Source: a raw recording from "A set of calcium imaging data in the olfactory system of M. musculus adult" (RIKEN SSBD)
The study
In vivo two-photon GCaMP imaging of the living adult mouse olfactory system (sensory neurons, their axon terminals in glomeruli, mitral/tufted cells), comparing activity during different nasal airflows and odors at several dilutions.

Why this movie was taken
It is one trial of a series with 'Hex' (hexanoic acid or hexanal) 1:100 under periodic or continuous airflow; this one is periodic, one artificial sniff per 0.6 s. Mitral/tufted cells of the olfactory bulb are filmed, probably their dendrites in glomeruli. Odor, airflow and structure are inferred; GCaMP variant and genotype are not recorded. Both panels show the same 509 x 24 µm strip, 0.66 µm per displayed pixel. Top: fluorescence in gray, lightly smoothed. Bottom: dF/F against the mean of 47-52 s, 4 µm blur: black no change, red +30%, yellow +80%, white +150% or more, blue -25%, cyan -50%. 207 frames, 0.106 s apart, each the mean of 3 scans, cover 47.0-68.8 s of a 76 s recording. Odor onset, about 54 s, is inferred from other trials in the series; no stimulus or breathing trace exists. Motion, bleaching and detector offset are uncorrected, so tissue shifts can mimic dF/F changes. The trial was not chosen for its content and may be uneventful.

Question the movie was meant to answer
Does mitral/tufted calcium change with the sniff cycle or around the inferred odor time, and if so where along the strip, when and in which direction?

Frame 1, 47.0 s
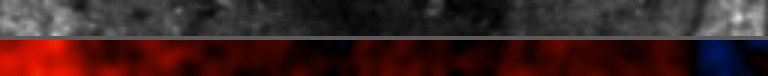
The mitral and tufted cells, the output neurons of the olfactory bulb, are being filmed in a living mouse, probably at their apical dendrites within glomeruli. In each glomerulus, axons of sensory neurons sharing one odorant receptor release glutamate onto these dendrites, while periglomerular and other local interneurons shape the response through inhibition. GCaMP reports the resulting calcium, lagging and smoothing the spikes. In other work, airflow alone can drive some sensory neurons, which are mechanosensitive, so mitral/tufted cells can follow sniffing without odor. Here air is drawn once per 0.6 s, about six frames per cycle, and the trial asks how that rhythm combines with the hexanoic acid or hexanal expected near 54 s.

At this moment, before the inferred odor, the tissue is not uniformly at rest. The bright neuropil at one end, perhaps one glomerulus, sits roughly 30% or more above its 47–52 s mean, the long middle stretch is only slightly above, and the bright patch at the opposite end is mostly a little below. These domains could be glomeruli at different phases or with different airflow sensitivity, the dip possibly reflecting inhibition. One frame cannot separate that from slow drift or tissue movement; recurrence every 0.6 s would favor sniff-locked activity.

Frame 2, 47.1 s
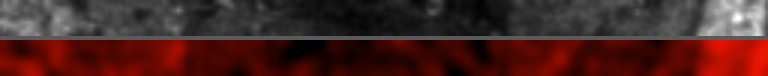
The mitral/tufted dendrites in the bright patch at one end, probably a single glomerulus, have apparently just been driven together: their GCaMP signal jumps from slightly below the mean to roughly 30% above it within 0.1 s. The rise fills the patch and stops sharply at the dark gap beside it, as expected if dendrites sharing one glomerular input receive a common burst of sensory glutamate, perhaps reinforced by tufted cells and dendrite-to-dendrite excitation. Its internal bright spots stay in place, which argues against sideways movement, though a shift in depth remains possible.

The opposite end does the reverse, falling from about 30% or more above its mean to perhaps half that, while the middle changes little. Two glomeruli at different sniff phases would fit. The earlier dip in the now-rising patch may therefore be just the trough before a sniff-driven rise, with no need for inhibition; repetition at 0.6 s is still the test.

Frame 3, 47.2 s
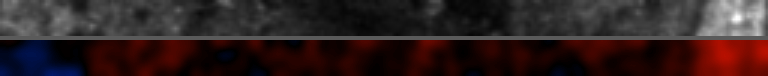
The mitral/tufted dendrites at the end opposite the bright patch are apparently losing calcium quickly. Their GCaMP signal has gone from about 30% above its mean at 47.0 s, through roughly half that, to slightly below the mean. The resolvable bright spots there dim without moving, so sideways slip is unlikely. The loss is confined to the last 55 µm or so, about the width of a small glomerulus, while the neuropil beside it stays slightly raised; the two probably belong to different glomeruli. Calcium clearance after an earlier burst could produce this, perhaps hastened by periglomerular inhibition. A loss of about a sixth of the fluorescence in 0.1 s is brisk for GCaMP decay, however, so a local shift in depth remains possible.

The bright patch holds most of its rise, probably reflecting continued firing or slow indicator decay. The two ends have thus swapped rank within 0.2 s, consistent with different sniff phases, though still less than one cycle has been seen.

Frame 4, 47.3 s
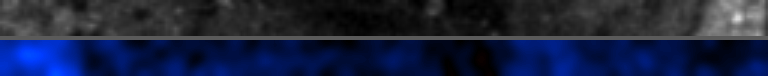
The whole strip loses signal together over this 0.1 s, but unevenly. The mitral/tufted dendrites of the bright patch fall from nearly 20% above their mean to about 5% below, and those of the opposite end sink from near their mean to about 20% below, each losing close to a fifth of its fluorescence. The middle neuropil slips only from slightly above its mean to slightly below, a loss of about a tenth.

A shared sniff-cycle trough, with firing pausing and calcium clearing everywhere, would give the common timing; the unequal depth would then mean that the two end territories are driven harder by airflow than the middle. A depth shift of the brain with breathing or heartbeat could also dim the strip together, but would less easily take twice as much from two separate territories. Detector offset may dilute the fractional loss in the dim middle, so this comparison is not decisive.

The contrast between the two ends persists, with the low end still bounded at about 55 µm, so the local difference lies beneath the shared fall.

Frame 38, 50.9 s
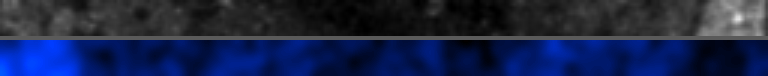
Before the inferred odor, the mitral/tufted dendrites repeat a stable rhythm, with different glomerulus-sized territories active at different phases. In each cycle since 47.3 s the 55 µm end domain swings from about 20–30% above its mean to about 25% below. The bright patch swings as widely, about 0.1 s later: at 50.6–50.9 s it jumps from near its mean to about +25% as the end domain is already declining, holds, then drops. The middle neuropil follows with a swing about half as large. The cycle lasts 0.60 s, one artificial sniff.

Airflow-driven sensory input is the likely pacemaker. Companion trials of the same strip under continuous airflow lack this rhythm, which argues against heartbeat or spontaneous breathing as its source. Sniff-locked tissue motion could still add to it, although the bright spots stay put and one territory is often below its mean while the other is above, which a shared depth shift would not give. The common trough is probably the pause between inputs.

The levels stay nearly the same over these six sniffs, so neither adaptation nor baseline drift is evident.

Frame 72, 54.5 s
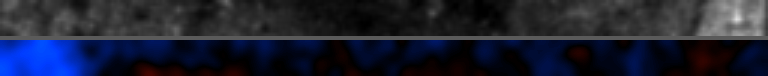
The mitral/tufted dendrites are still following the pre-odor rhythm about half a second after the inferred odor onset, with no clear odor response yet. In the latest cycle the 55 µm end domain falls steadily over 0.3 s from just over 20% above its mean to about 25% below. The bright patch, slightly below its mean at first, jumps to about +25% within 0.1 s, then slips back to near its mean. This order and these levels match the cycles at 47 and 51 s, so neither territory's phase nor swing has visibly changed.

The middle neuropil is just below its mean, a few percent higher than at the same phase of the 50.9 s cycle. It normally reaches its trough about 0.1 s after this phase, as it did at 54.0 s at about 15% below its mean, so the floor of the present cycle has not been reached. So small a difference lies close to the cycle-to-cycle variation, and I would not call it odor excitation. The odor may not have arrived, or these glomeruli may respond weakly to it.

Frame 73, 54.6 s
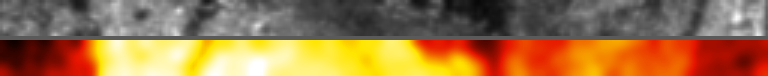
The mitral/tufted dendrites have probably just received their first odor-loaded sniff. Within 0.1 s the GCaMP signal through the middle of the strip leaps from near its mean to roughly +80–150% beside the 55 µm end domain, and neuropil beyond the dim gap reaches about +40–60%. Such grading fits glomeruli whose receptors differ in sensitivity to the odor. Synchronous sensory glutamate, perhaps amplified by external tufted cells, could explain the speed.

This cannot be a phase of the resting rhythm, because at this phase every territory should be near its trough, the middle about 10–15% below its mean. Judged against that rhythm, the end domain and bright patch respond too, although they stand at only about +13% and +20%. The end domain would normally be about 15% below its mean and the patch about 20–25% below. Both therefore seem to share the excitation, adding roughly 30–45% of their mean fluorescence.

The sharp border and stable dark gaps argue against movement as the main cause, though it may add to the strip-wide rise. Whether the response persists remains to be seen.

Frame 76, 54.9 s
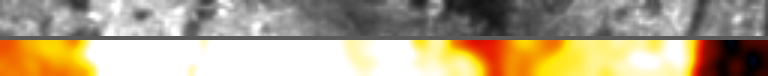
The odor-driven burst persists and is still building through the middle, where mitral/tufted dendrites climb past +150% within 0.1 s and reach about +210% by 54.9 s in the more brightly labelled parts, about +160% near the dim gap. Continued firing or slow GCaMP decay could hold them there. Beyond the dim gap, neuropil climbs from about +50% to +80–150%, peaks near 54.8 s and eases slightly, probably a second glomerulus driven less strongly. The 55 µm end domain peaks near +65%, of which its usual rhythmic rise may supply part.

The bright patch behaves differently: it holds about +20% at 54.7 s, when it would normally be about 25% below its mean, then slips to near its mean as its neighbours stay high. Its spots stay fixed, so a shared depth shift cannot explain this. Its rhythmic jump was due at about this moment and has not come. An early odor-driven excitation followed by inhibition, perhaps lateral inhibition recruited by the active neighbours, would fit; so would a shift in the timing of its sensory input. The next frames should tell.

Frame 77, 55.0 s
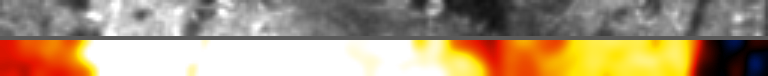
The bright patch has now missed its rhythmic calcium rise. By the earlier cycles its mitral/tufted dendrites should have jumped to about 25% above their mean near 54.9 s and still be raised, but they sink from around the mean to slightly below it, with spots near -10%. A simple one-frame delay now looks unlikely. Lateral inhibition through periglomerular or short-axon cells recruited by the active neighbours is one possibility. Strong lateral inhibition is scarce among mitral/tufted cells in anesthetized mice, however [PMC6367436], and nothing here reports it directly. Reduced sensory input or a larger phase shift are equally open, and one missed rise is thin evidence.

The 55 µm end domain falls from about +60% to about +40%, as it does at this phase of the resting rhythm. Sniff-locked decline probably continues there on top of an odor-raised level.

The neuropil beyond the dim gap eases again, losing its +150% spots and settling near +55–95%, as expected of calcium clearing between sniffs. The middle stays on its plateau near +205–215%, about +160% near the gap, with no decline yet.

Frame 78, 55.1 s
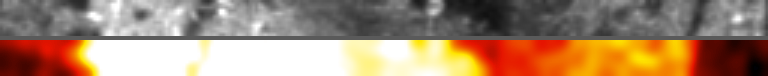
The odor-activated mitral/tufted dendrites are entering the trough between sniffs, and calcium is clearing from several glomerular territories at once. The 55 µm end domain drops from about +40% to about +20%, and the neuropil beyond the dim gap from about +55–95% to +40–65%. The middle eases for the first time, from roughly +205–215% to about +190%, and from about +160% to +145% next to the gap. In the resting rhythm the strip is also falling to its lowest around this phase, so sniff-locked pauses in sensory input probably continue, with the odor lifting the trough far above baseline.

The bright patch goes the other way, from slightly below its mean to just under +10%, at a phase when it would normally be about 10% below. A shared depth shift cannot easily produce these opposite changes. Its dendrites may be recovering as lateral inhibition wanes, or receiving a small, delayed sniff-driven input. The rise is small enough to need confirmation in the next cycle.

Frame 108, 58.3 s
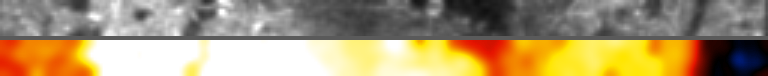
The mitral/tufted dendrites hold their odor response over several more sniffs while the troughs between bursts deepen. In the middle the peaks fall only from about +215% to about +180%, but the troughs sink from about +190% to +120–130%. Beyond the dim gap, the trough goes from about +40–65% at 55.1 s to +25–40% at 58.1 s. The 55 µm end domain's peaks slip from about +70% to +50%. Sniff-locked input is therefore riding on an odor-raised level, with mild adaptation at the peak. The deeper trough could reflect sensory adaptation, stronger feedback inhibition or faster clearance.

The bright patch never regains its usual +25%, but neither does it reach its usual −25%: it moves only between about +10% and −12%, so the odor has flattened its rhythm more than lowered its mean. What remains runs opposite to its neighbours, lowest when they are high. Lateral inhibition would fit; so would a steadier or oppositely timed odor input. Companion trials of the same strip under continuous airflow favour some direct excitation, because there the odor at first about doubles this patch's fluorescence and it still runs opposite to its neighbours. The fixed bright spots argue against movement.

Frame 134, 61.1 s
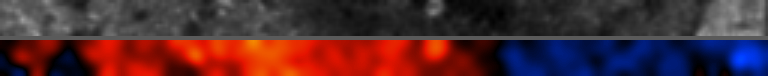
The mitral/tufted dendrites abruptly lose most of their odor-driven calcium after several further sniffs of near-steady response. The middle still peaks at +180–190% at about 60.3 s, then falls to about +65% by 60.7 s. The sniff due near 60.9 s leaves only a shoulder at +50–65%, and by 61.1 s the level is +20–35%. The neuropil beyond the dim gap keeps peaks near +100% until then and is now about 10% below its mean, close to where the resting rhythm would put it. Odor withdrawal at about 60.4 s is likely, since the steady peaks before the collapse do not look like progressive adaptation, but its offset is unrecorded. The more strongly driven glomeruli may stay raised through lingering odor, prolonged firing or slow clearance. The 55 µm end domain, whose odor peaks had already declined from about +50% to +20%, is near its mean, still above its usual trough at this phase.

The bright patch lies near its mean from 60.6 to 60.9 s without its rhythmic rise, then slides to about −15%, with its core near −20%. It now sinks together with its neighbours, so the opposition seen during the odor no longer holds. Lasting inhibition or reduced sensory drive could explain this.

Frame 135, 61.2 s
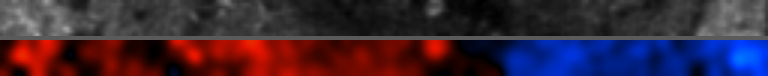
The mitral/tufted dendrites of the 55 µm end domain gain a little calcium while every neighbour keeps losing it. The domain rises from about 7% to 17% above its mean, brightest in a few spots. This is probably not its resting airflow rhythm simply resuming, because at this phase it would normally be about 25% below its mean and would peak about 0.2 s later. A delayed or rebound excitation after the odor is an alternative; companion trials under continuous airflow show a similar late bump in this domain after their odor responses collapse. The adjoining middle falls from about +20–35% to +10–20%. At about this sniff phase, at 54.6 s, the middle leapt with the first odor-driven input, so the missing rise supports odor withdrawal.

Beyond the dim gap, neuropil sinks from about −10% to −15%, which is simply its usual trough at this phase, so its odor excitation seems to have ended without a clear undershoot. The bright patch, at about −25%, is likewise near its resting trough; what it has lost is the rise that should have come before. A strip-wide depth shift would not readily raise one end while lowering everything else.

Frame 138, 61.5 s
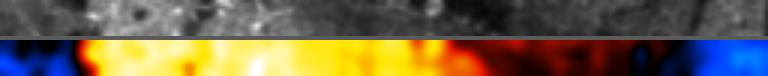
The mitral/tufted dendrites of the middle fire up again. Their GCaMP signal edges up to about +20–35% at 61.3 s, leaps to +65–100% by 61.4 s and reaches +80–120% at 61.5 s. This burst is weaker than those during the odor and comes roughly 0.1 s later in the sniff cycle, close to the phase at which the middle peaked before the odor. That timing suggests the airflow-driven input has returned, several times larger than at rest; residual odor carried by each sniff, or raised excitability after the odor, could enlarge it. Companion trials under continuous airflow show no such burst after their odor responses collapse, so the sniff pulse seems to be required.

The 55 µm end domain falls from about +17% to about 10% below its mean as its neighbour surges. At rest it would still be raised at this phase, so lateral inhibition is plausible, though lost or shifted sensory input could do the same. The sharp border argues against movement.

Beyond the dim gap, neuropil rises from about −15% to about +5–15%, matching its resting peak. The bright patch stays near −25–30% when it should be about 25% above its mean, so its rhythmic rise is missing again.

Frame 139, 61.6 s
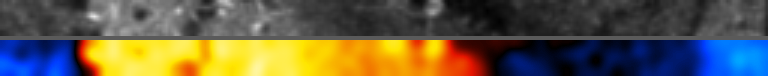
The mitral/tufted dendrites of the middle have passed the peak of this weaker, late burst, and calcium is beginning to clear as the sniff-driven input wanes. Next to the dim gap their signal slips from about +80% to +65%, while nearer the 55 µm end domain most stays at +90–100%. That gap-side part also reached less than the rest in the first odor burst, so it may be a less strongly driven territory, although detector offset would shrink the fractional change in such dim tissue.

Beyond the dim gap, neuropil falls from slightly above its mean to about −5%, a little lower than its resting rhythm would be at this phase. It seems to have received an ordinary small sniff input with little left from the odor.

The end domain sinks further, to about −20%, and the bright patch to about −35%, consistent with continued inhibition or reduced drive. The whole strip loses roughly a tenth of its fluorescence together, which is expected as every territory leaves the sniff peak, but a small depth shift could contribute despite the fixed spots.

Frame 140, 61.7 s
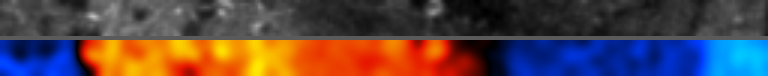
The mitral/tufted dendrites of the middle are now clearing calcium steeply between sniffs, mainly where the late burst was strongest. Next to the 55 µm end domain their GCaMP signal drops from about +90–100% to +55–65%, and toward the dim gap from about +65% to +40%. One sniff earlier, at 61.1 s, they stood at about +20–35%, so this larger burst leaves the middle higher than it was, though its trough may still be to come.

The end domain stays near −20%, close to its resting level for this phase, but it reached this without the rise that normally precedes it. Neuropil beyond the gap sinks from about −5% to −15%, about its resting trough. The bright patch goes from about −35% to −43%, its lowest level so far and well below any resting trough, when at rest it would be near its mean. Lasting inhibition or loss of sensory drive could explain that.

The middle loses nearly a fifth of its fluorescence, the neuropil beyond the gap and the patch about a tenth, and the end domain almost none, which weakens the idea of a shared depth shift.

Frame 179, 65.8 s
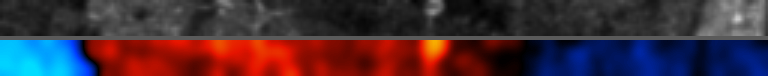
The mitral/tufted dendrites have changed roles since 61.7 s: those of the bright patch have largely recovered, while those of the 55 µm end domain have sunk to their lowest level. The patch bottoms out near −45% at 62.4 s, then its peaks climb sniff by sniff; it now swings from about its mean to +10–20% and down to −10%, with its bright spots fixed, so its sniff-locked input is returning and the loss was reversible. The end domain slides to −45 to −50% by 64–65 s and is still at −38 to −45% in all four phases, with only a small rhythm. In companion trials under continuous airflow this domain rests about 30% below the present mean without sniff pulses, so losing its airflow drive alone would not take it so low. Post-odor inhibition or fatigue of its own sensory neurons could; its sharp border makes bleaching or a strip-wide depth shift unlikely.

In the middle, the late burst recurs at every sniff, peaking near +115% at 62.2 s, +80–95% in the next two sniffs and only +40–55% from 63.9 s. It now starts near its mean and peaks at +40–55%, so the odor-raised baseline has gone. Fading odor or declining excitability could explain the stepwise loss.

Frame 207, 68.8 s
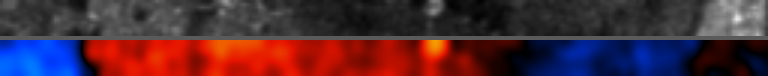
The mitral/tufted dendrites are returning to their sniff rhythm at different rates. Five sniffs after 65.8 s, the bright patch jumps from about −20% to +10% within 0.1 s, peaks near +15%, then falls to around its mean. Its swing is close to that before the odor, on a slightly lower level and nearly 0.1 s earlier in the sniff, so the loss of its rhythm has largely reversed.

The 55 µm end domain recovers steadily: its peaks climb from about −35 to −40% near 65.7 s to about −5% in this cycle before it slides to about −30%. Its rhythm is back at its resting phase with roughly half its resting swing on a lower level, so lingering inhibition or weak sensory drive is probable.

The middle still bursts at each sniff from near its mean, at about the phase it had before the odor. The peaks grew from +40–55% at 65.8 s to about +55–65% at 66.9 s and are now +45–50%, roughly twice the resting swing. Simple fading odor should have shrunk them steadily; a lasting change in excitability or inhibition, or residual odor, may sustain them. Movement could add to the shared rise, but fixed spots and the end domain, which does not rise with it, argue against movement as the main cause.

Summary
Mitral/tufted dendrites, probably grouped by glomerulus, receive sensory glutamate and local inhibition at every artificial sniff. Before odor they follow a stable 0.60 s rhythm in which territories peak at different phases: the 55 µm end domain swings between about +25% and −25%, the bright patch swings as widely about 0.1 s later, and the middle about half as much (47.0–47.3, 50.6–50.9 s). At 54.6 s every territory rises above its expected resting level. The middle reaches about +210%, the neuropil beyond the dim gap about +75–145%, and the end domain about +70%. The bright patch rises briefly to +20% and then loses most of its rhythm.

Peaks in the middle fall only slightly until about 60.3 s, while the troughs between sniffs deepen. The middle then drops from about +180% to +65% within 0.4 s, and the next sniff evokes only a shoulder. Odor probably stopped around then. From 61.5 s sniff-locked bursts return in the middle, near +120% at first and about +50% from 63.9 s. The bright patch falls to about −45% at 62.4 s and regains its rhythm by about 65.8 s. The end domain sinks to about −50% near 65 s and is only partly recovered by 68.8 s.

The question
The movie answers the question clearly for calcium changes, but only partly for their cause. Calcium varies with the sniff cycle, at 0.60 s in every territory and with different phases. Two companion trials of the same strip under continuous airflow lack this rhythm before and after odor, so the sniff pulses drive it. About 0.6 s after the inferred onset, calcium rises abruptly in the middle, beyond the gap and in the end domain (54.6–55.1 s). In the bright patch it rises briefly, and then the swing shrinks from about ±25% to about ±10% around a nearly unchanged mean. After the odor it falls in the bright patch (61.7 s) and end domain (65.8 s). A second periodic trial repeats the whole sequence. Without stimulus or breathing traces, odor timing is inferred. Airflow-locked movement may contribute to small swings, though not readily to the large, sharply bounded response.

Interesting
1. Sniff-locked bursts in the middle are about twice as large after odor as before and do not shrink steadily from 63.9 to 68.8 s. They sit close to the resting sniff phase rather than the slightly earlier odor phase, and no such bursts follow odor under continuous airflow. Residual odor or a lasting gain change could explain this. The change is fairly certain, its cause is not. Blank-air trials, an odor-concentration sensor and longer recordings would separate them.

2. The bright patch loses its rhythm while its neighbours respond. Lateral inhibition is possible, but under continuous airflow the same odor about doubles the patch's fluorescence from a lower pulse-free level. Odor may therefore replace rather than add to its airflow drive, through competition at its receptors, saturation, or inhibition that scales with input. In other mitral/tufted glomeruli, stronger odor excitation brings more suppression [PMC11908152]. Imaging its sensory axons, or silencing periglomerular or short-axon cells, would test this.

3. The end domain is excited during odor but sinks to about −50% afterwards, outlasting the patch's loss. This is below its pulse-free level under continuous airflow, about −30% on the same scale, and it dips after odor there too. Loss of airflow drive alone is therefore not enough; receptor-neuron fatigue or slow inhibition could do this. I am fairly sure of the drop, less so of the mechanism. A calcium-independent reference dye would exclude movement; axon imaging and GABA blockade would separate the two causes.

